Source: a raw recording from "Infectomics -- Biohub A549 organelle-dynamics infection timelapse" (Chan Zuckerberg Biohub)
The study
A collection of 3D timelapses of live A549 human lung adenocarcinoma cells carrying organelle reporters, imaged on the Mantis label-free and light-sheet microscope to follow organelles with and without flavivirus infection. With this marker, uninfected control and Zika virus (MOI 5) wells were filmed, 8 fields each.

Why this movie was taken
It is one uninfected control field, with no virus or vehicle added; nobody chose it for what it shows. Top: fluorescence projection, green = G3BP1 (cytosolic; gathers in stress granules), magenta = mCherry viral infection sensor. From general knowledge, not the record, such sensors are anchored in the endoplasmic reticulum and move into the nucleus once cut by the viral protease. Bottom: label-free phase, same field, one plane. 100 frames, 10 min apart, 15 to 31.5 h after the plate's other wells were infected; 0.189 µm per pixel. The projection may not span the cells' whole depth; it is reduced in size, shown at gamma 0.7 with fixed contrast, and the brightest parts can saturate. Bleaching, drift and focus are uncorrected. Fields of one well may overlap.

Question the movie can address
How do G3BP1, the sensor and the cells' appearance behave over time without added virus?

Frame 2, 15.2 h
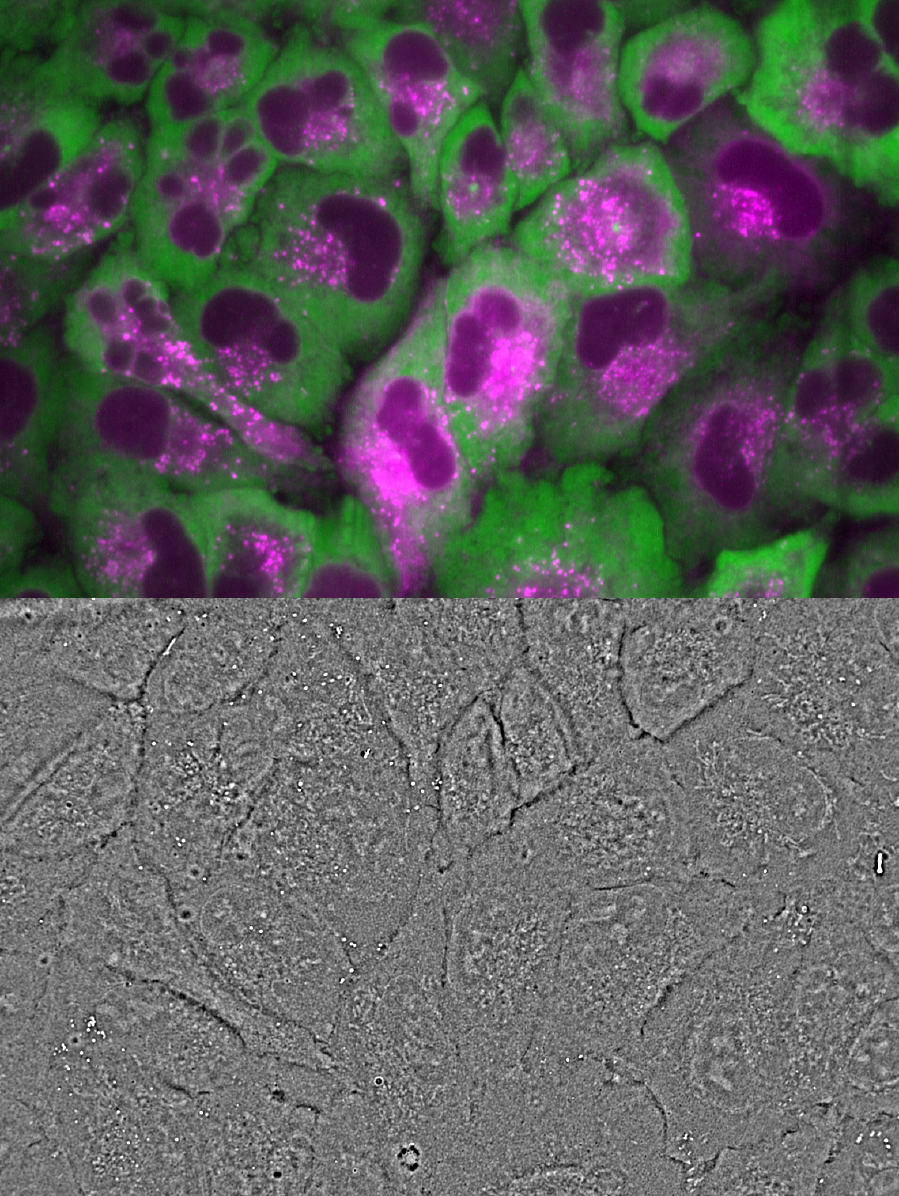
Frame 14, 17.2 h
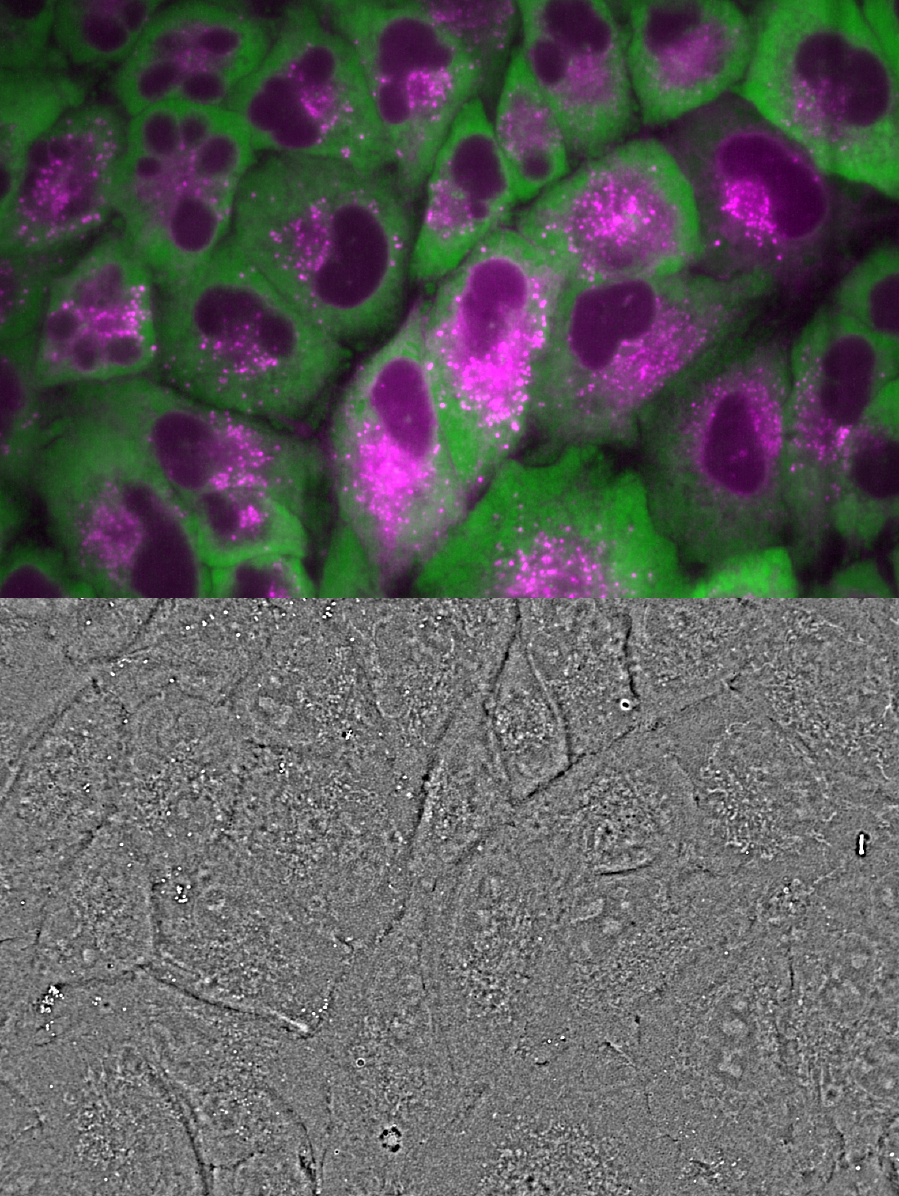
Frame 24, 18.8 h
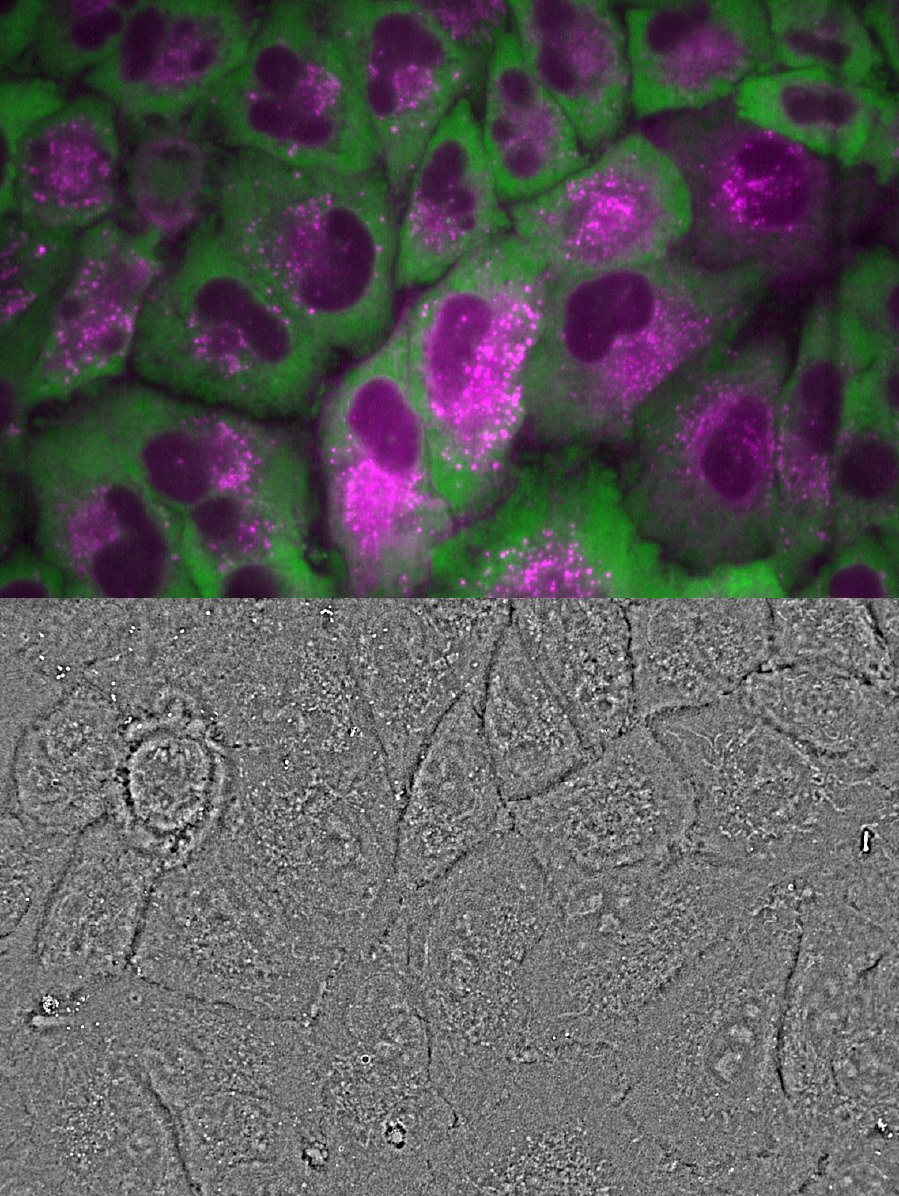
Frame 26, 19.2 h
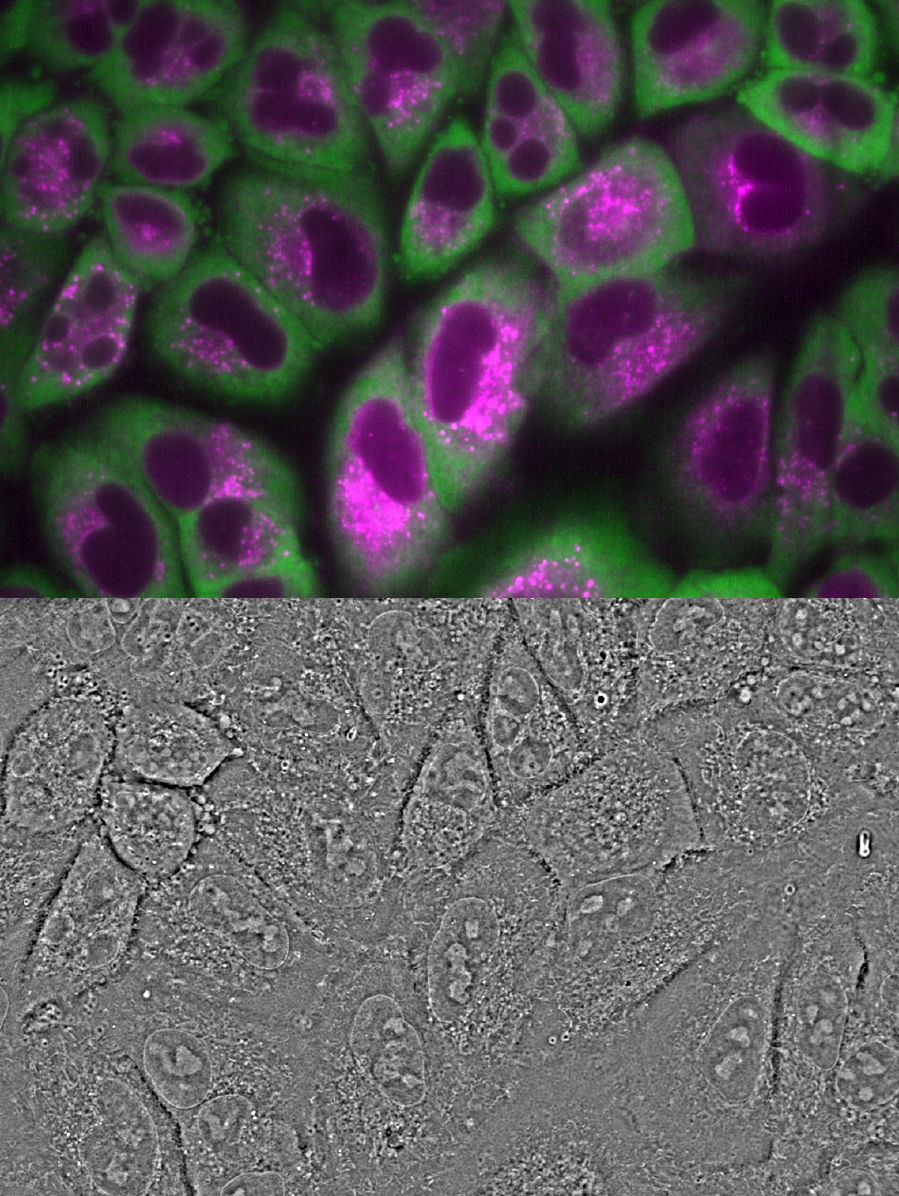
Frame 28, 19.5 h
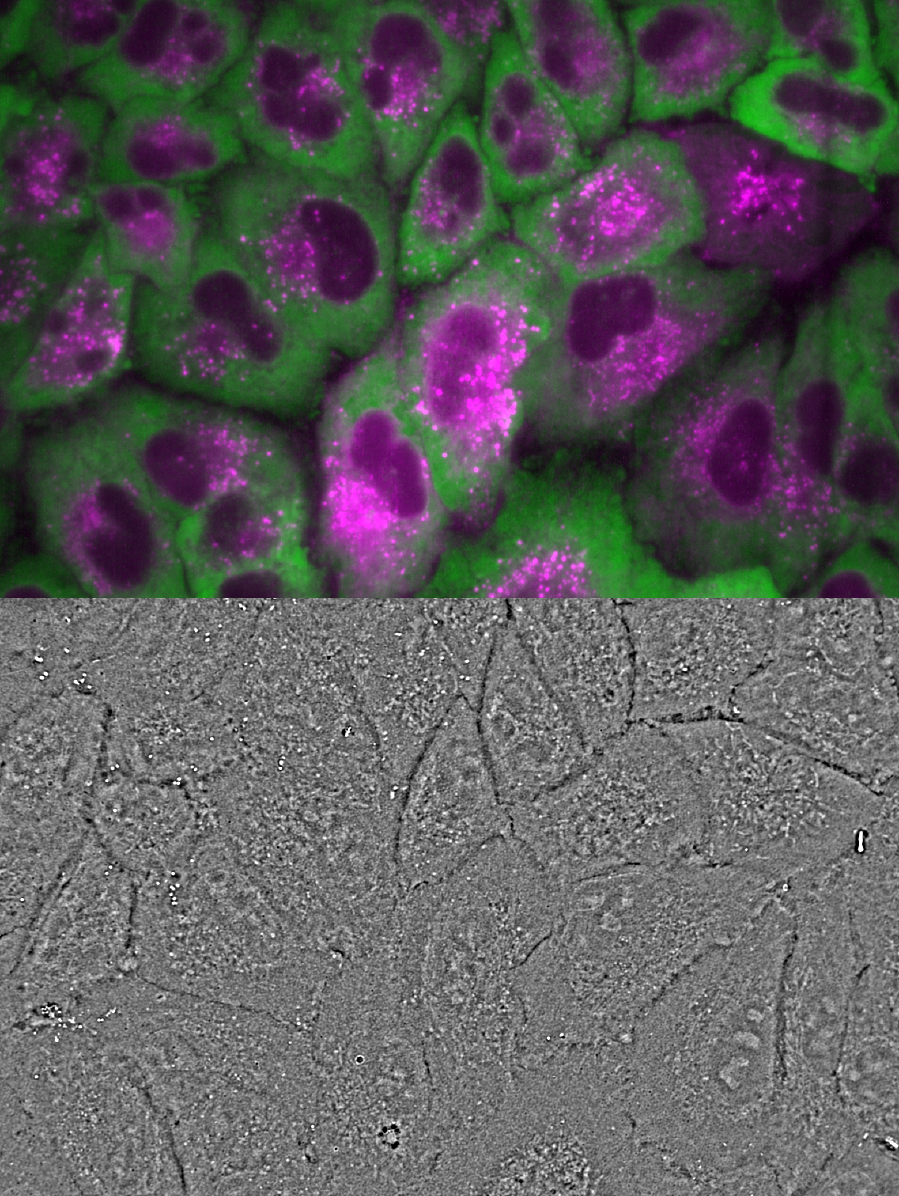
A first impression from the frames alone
The later nuclear G3BP1 specks may be a long-lived body first seen inside the vesicle cluster. The cell with late nuclear specks already has a compact G3BP1-rich dot at the centre of its sensor vesicles at 15.2 to about 15.8 h. From about 21 to 23 h one or two specks appear by the nuclear notch. They are clear at 24.3 and 25.5 h and among the brightest G3BP1 points at 31.3 to 31.5 h. The cell can be followed throughout and does not divide. Vesicles gathered around one dot suggest a microtubule-organizing centre, so the specks could be centrosomes, or an aggregate held near them, lying in a nuclear invagination. A true intranuclear G3BP1 condensate is the main alternative. Neither is the scattered pattern of stress granules. Continuity of the dot between about 16 and 21 h is a guess, because it is not visible throughout.

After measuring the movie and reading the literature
Bright cytoplasmic protein spots in a nuclear pocket
In one uninfected lung cancer cell, two spots of the normally cytoplasmic protein G3BP1 stayed within the outline of the nucleus for at least seven hours, probably in a membrane-lined pocket of cytoplasm, and they are probably not the dot seen earlier elsewhere in the cell, which faded away.

The decisive test, following the spots through the raw z-stack, could not be run, and everything about the late specks rests on one cell. Within that limit, both of the first reader's sightings are real, but the link between them is not supported.

The early dot stands at about twice the cytosol level, where the sensor vesicles leave a clear centre. Over three hours it loosens into a wispy rosette and falls to 1.1 times cytosol; by frame 22 it is gone. By eye, similar juxtanuclear dots occur in 3 of 3 other control movies, one from a well without the sensor. A centrosome is plausible from position only.

The nuclear specks are first seen faintly at 21.3 h, when the plane cuts this nucleus. From 24.3 h they are measurable in 41 of 44 frames. The brightest frames reach two to three times cytosol, but only 16 of 41 peaks exceed 400 and one is below cytosol. Focus jumps could produce the apparent onset and brightening, so neither is claimed; persistence for seven hours is.

The sensor channel gives the best clue. Sensor, thought to mark ER membrane, is raised at the speck in 37 of 41 frames, by 26 units on average, against 0.1 at a control place on one side. It is not green leakage: about 1,800 bright G3BP1 spots in infected cells show none. In lower planes strands run towards the nuclear edge. This favours a membrane-lined pocket of cytoplasm, about 65%.

Several measurements go the other way. The sensor does not form a significant hollow rim on average. Frames 39, 58 and 73 show no core excess. Weaker nuclear specks elsewhere carry sensor more often than chance, yet 43-63% lack a clear excess, including the three strongest in one field. A projection could also stack a dot above or below the nucleus, and could exaggerate the enrichment over cytosol. A free condensate, overlap or autofluorescence therefore remain open.

No equally bright nuclear speck was found in other cells of the main movie or in the 2 other fields of the well tested with the nuclear mask. Nuclear invaginations with a cytoplasmic core are well known (PMC9243388), and toxin-treated cells concentrate mRNA-binding proteins in them (PMC6824578; PMC7963068). What might be new is G3BP1 enrichment there in a live untreated cell; eight searches found no report of it, and the record has no paper.

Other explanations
For the late specks, sharing the remaining 35%: true membrane-free intranuclear condensate, about 12% (compact, no significant rim; against, sensor excess and strands). Vertical overlap, dots above or below the nucleus in the projection, about 13% (cannot be tested without z; against, specks are sharpest when the plane cuts the nucleus). Autofluorescence such as lipofuscin, about 5% (both channels raised; against, broad sensor signal). Other, about 5%. A centrosome pair inside the pocket is a sub-case of the pocket, about 10% (two dots near a notch; against, the vesicle cluster lies beside the nucleus, not around the specks; no other bright nuclear pair). One long-lived body throughout (a separate question): about 10%. Focus artefact: the onset at 21.3 h and the brightening may be focus alone, since earlier frames do not cut this nucleus; neither is claimed.

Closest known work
Nearest, PMC6824578 (passages opened): genotoxin-induced type II nucleoplasmic reticulum concentrates UNR, PABPC1, eIF4F factors and poly(A) mRNA; transient, reversible, shares components with stress granules. Same: cytoplasmic mRNA-binding proteins concentrated in nuclear invaginations. Differs: genotoxin treatment, fixed Hep3B cells and tumours; searching it for G3BP and A549 returned no passage naming either. Left as new: possible G3BP1 enrichment in such a pocket in one live untreated cell. PMC7963068 (passages opened): p62 bodies and UNR foci in toxin-induced nucleoplasmic reticulum. PMC9243388 (passages opened): review; type II invaginations have a cytoplasmic core, are stable through interphase and occur in many tumour lines. PMC6657421 (opening only): asks whether nuclear clefts hold intranuclear inclusions. PMC11998503 (abstract only): a viral protein brings G3BPs into the nucleus; no virus here.

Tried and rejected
Core-versus-rim sensor test: not significant. Speck position or brightness against a crude focus proxy (5th percentile of green): rho about -0.09 and -0.08, uninformative, so the tilted-channel idea rests on looking. First nuclear-speck scan printed nothing, probably a time-out; the second found mostly gaps and cell edges, so only the stricter mask is used, and even that includes at least one likely false hit (sensor excess -147). Bleed-through tested and rejected. Phase does not show this nucleus in early frames, so the early dot could not be placed relative to it. Frame 1 is defocused and unused.

